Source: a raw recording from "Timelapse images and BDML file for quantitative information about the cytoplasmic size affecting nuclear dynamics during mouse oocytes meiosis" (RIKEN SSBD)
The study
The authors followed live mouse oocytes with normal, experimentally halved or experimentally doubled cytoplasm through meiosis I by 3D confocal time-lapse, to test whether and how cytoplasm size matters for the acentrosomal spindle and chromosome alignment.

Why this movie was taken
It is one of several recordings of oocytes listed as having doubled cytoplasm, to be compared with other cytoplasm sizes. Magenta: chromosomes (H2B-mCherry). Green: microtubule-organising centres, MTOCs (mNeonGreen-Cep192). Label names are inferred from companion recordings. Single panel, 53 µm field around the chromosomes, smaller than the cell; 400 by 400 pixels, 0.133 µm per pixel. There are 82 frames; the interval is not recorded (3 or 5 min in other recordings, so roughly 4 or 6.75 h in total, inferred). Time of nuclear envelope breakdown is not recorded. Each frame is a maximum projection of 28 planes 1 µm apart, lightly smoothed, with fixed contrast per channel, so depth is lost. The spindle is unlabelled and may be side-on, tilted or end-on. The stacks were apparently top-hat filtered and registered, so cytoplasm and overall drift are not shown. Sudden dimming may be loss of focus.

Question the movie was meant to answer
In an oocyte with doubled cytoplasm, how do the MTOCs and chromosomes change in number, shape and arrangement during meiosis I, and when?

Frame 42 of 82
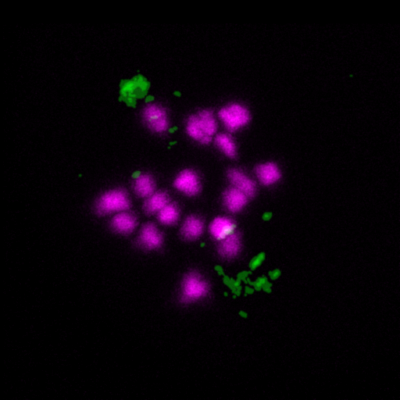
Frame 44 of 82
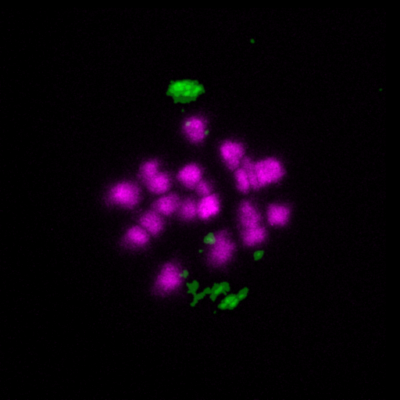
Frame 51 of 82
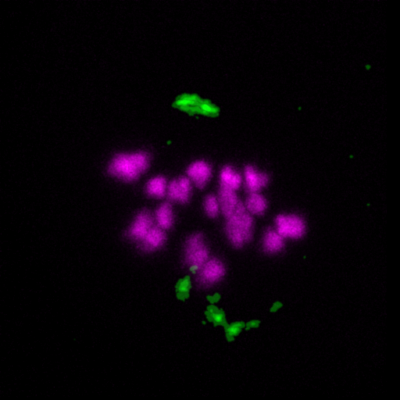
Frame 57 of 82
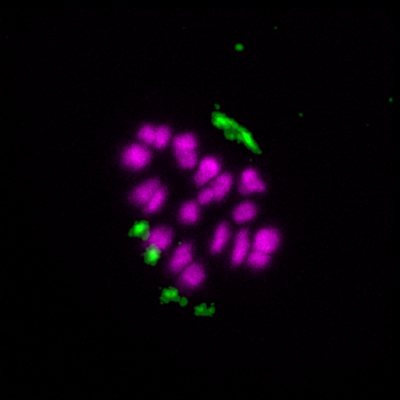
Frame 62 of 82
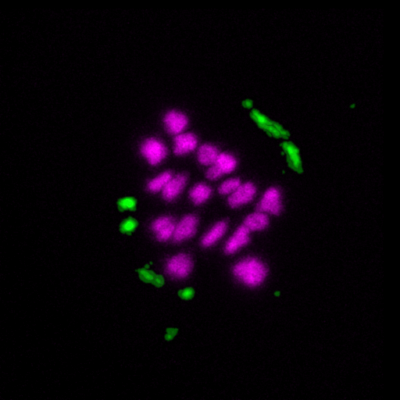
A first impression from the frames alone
The two poles exchange their states of organisation: the compact MTOC spreads into a beaded arc while the diffuse pole condenses into a few bright foci. Seen: at frames 42-44 one pole is a single Cep192 body 4-5 µm across and the other is a scatter of small granules. By frames 61-76 the first is an arc of about 11-14 µm with beads and parallel strands, while the second has become a bright pair plus one or two other clusters. Inference: a shared maturation programme for pole material would predict that both poles condense or both spread, but here they change in opposite directions in one cytoplasm. Local influences may decide, such as the number of attached bivalents, distance to cortex, or whether MTOC material was already fragmented. Known: mouse oocyte MTOCs fragment and cluster without centrioles. The opposite trajectories are not explained by the background. Changing tilt can alter arc width but would not turn many granules into a few bright foci.

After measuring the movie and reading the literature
Two spindle poles start differently, then become alike
In one mouse egg cell a spindle pole that began as a single compact body stretched out while the opposite pole's scattered granules merged, so the two ended with similar width and amount of pole material rather than swapping states; why this happened was not tested.

The claim was that the two poles of one doubled-cytoplasm oocyte exchange states of organisation, and that this speaks against a shared maturation programme. First, what could not be tested: 3D extent, cortex distance, attached bivalents and origin of the pole material are not in this projected movie. Cause is therefore open.

In this one cell the described changes are mostly real. The upper pole is a body about 5 µm long at frames 42-44 and reaches 14-15 µm at frames 68-72, ending near 10-11 µm. The lower pole drops from a median of five countable pieces to two and doubles in mean brightness. Turning alone is a poor explanation for the lengthening: a flat disc never looks longer than its diameter, and the body measured 4.7-5.9 µm at frames 28-33 and 42-50. A rod along the viewing axis is not excluded, and overlap can hide foci.

'Exchange' overstates it. The lower span stays near 12 µm, and its clusters form a cap facing the upper band. Thresholded signal rises at both poles, with a ratio of about 0.85-1.2. Projected area and mean brightness do differ between the poles, but the lower area fall depends on threshold. The poles look convergent rather than swapped.

Their starts differ. From frame 4 a peripheral body, at first 15-16 µm from the chromosomes, stays compact, arrives at about frames 18-24 and becomes the main body of the upper pole; neighbouring granules join it. The lower pole arises from many small pieces among the chromosomes. Its link to a body in frames 1-3 failed my check, so I drop it.

Of three other doubled cells measured per pole, one (L1) weakly repeats opposite courses, one (L4) has both spans rising, and in one (L14) neither pole lengthens. The control could not be tracked per pole; one of its poles shows a ring. So neither opposite courses nor broadening is universal, and nothing here is shown to belong to doubled cytoplasm.

The nearest paper opened, PMC4501430, reports fragmentation near chromosomes, merging into two poles and transient asymmetry that equilibrates. Broad poles are also normal (PMC5797964). One programme acting on fragmented and unfragmented material is enough, but local influence is not excluded; prior fragmentation, one influence the first reader proposed, fits. The likely source paper could not be read. What is left as new is small: one pole whose main body came from a largely unfragmented peripheral MTOC, in one cell, in projection.

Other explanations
(1) Projection: a constant ring, disc or rod turning. Could produce part of it: width varies as the spindle rolls, and strands could be a ring near edge-on. Against as sole cause: a flat circular disc keeps its long axis at any tilt; that axis was about 4.7-5.9 µm in the frames measured at 28-33 and 42-50 before reaching 14-15. A rod along z is not excluded. The late fall to 10-11 may be tilt. Probability 0.15 as main cause. 
(2) Overlap of foci at the lower pole: pairs touching explain part of the count after frame 66; the change from granules to 4 clusters at frames 44-55 is seen without obvious overlap. 0.1. 
(3) Pole-specific local control by cortex distance or attached bivalents: untested, not excluded; L1's weak repeat leaves it open. 0.1. 
(4) Doubled cytoplasm as cause: 1 of 3 doubled cells besides this one repeats, weakly; control not comparable. 0.05. 
(5) Transfer of material between poles: granules lie between poles at frames 34-44, but thresholded signal rises at both. It may add to the upper pole. Counted within the main reading.

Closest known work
Nearest opened: PMC4501430 (Clift and Schuh 2015; passages). MTOCs near the chromosomes rise from 3±2 to 26±11 pieces and merge again as the two poles assemble; asymmetric spindles are seen briefly in controls and equilibrate; cytoplasmic MTOCs are said to merge in; nuclear-envelope dynein stretches MTOCs. Same: fragmentation, coalescence, equalising poles. Left as new: per-pole courses in one cell, and a pole whose main body came from a peripheral, largely unfragmented MTOC and later lengthened. 
PMC5797964 (passages): aMTOCs sort and cluster; poles are less focused and barrel-shaped. Same: clustering, broad poles. Different: no opposite per-pole courses in passages read. 
PMC7253481 (passages): same laboratory, bipolarisation; no pole-shape match in passages read. 
PMC12214816 (passages): used to identify the source. 
PMC8024892 and PMC5716262: tried, not in the open collection, not read.

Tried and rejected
My first reading linked the peripheral body to one of two large bodies in frame 1. Narrowed: between frames 3 and 4 it would have moved about 39 µm ((88,135) to (273,360) px) while the chromosome centre barely moved, and its size fell from Feret 5.9 to 3.1 µm, so it may be another body or one entering the volume; only frames 4 on are used. K-means pole assignment gave inflated spans (24-30 µm) from cytoplasmic specks and was replaced by seeded tracking. The tracker also lost one L4 pole piece at frame 72 (signal 328) and failed in EF (ended in error); EF was measured by component. Saturation and quantisation checked: signal is used only for direction and rough ratio. Focus loss at frames 5-9 precedes the claimed interval but weakens the early tracking.

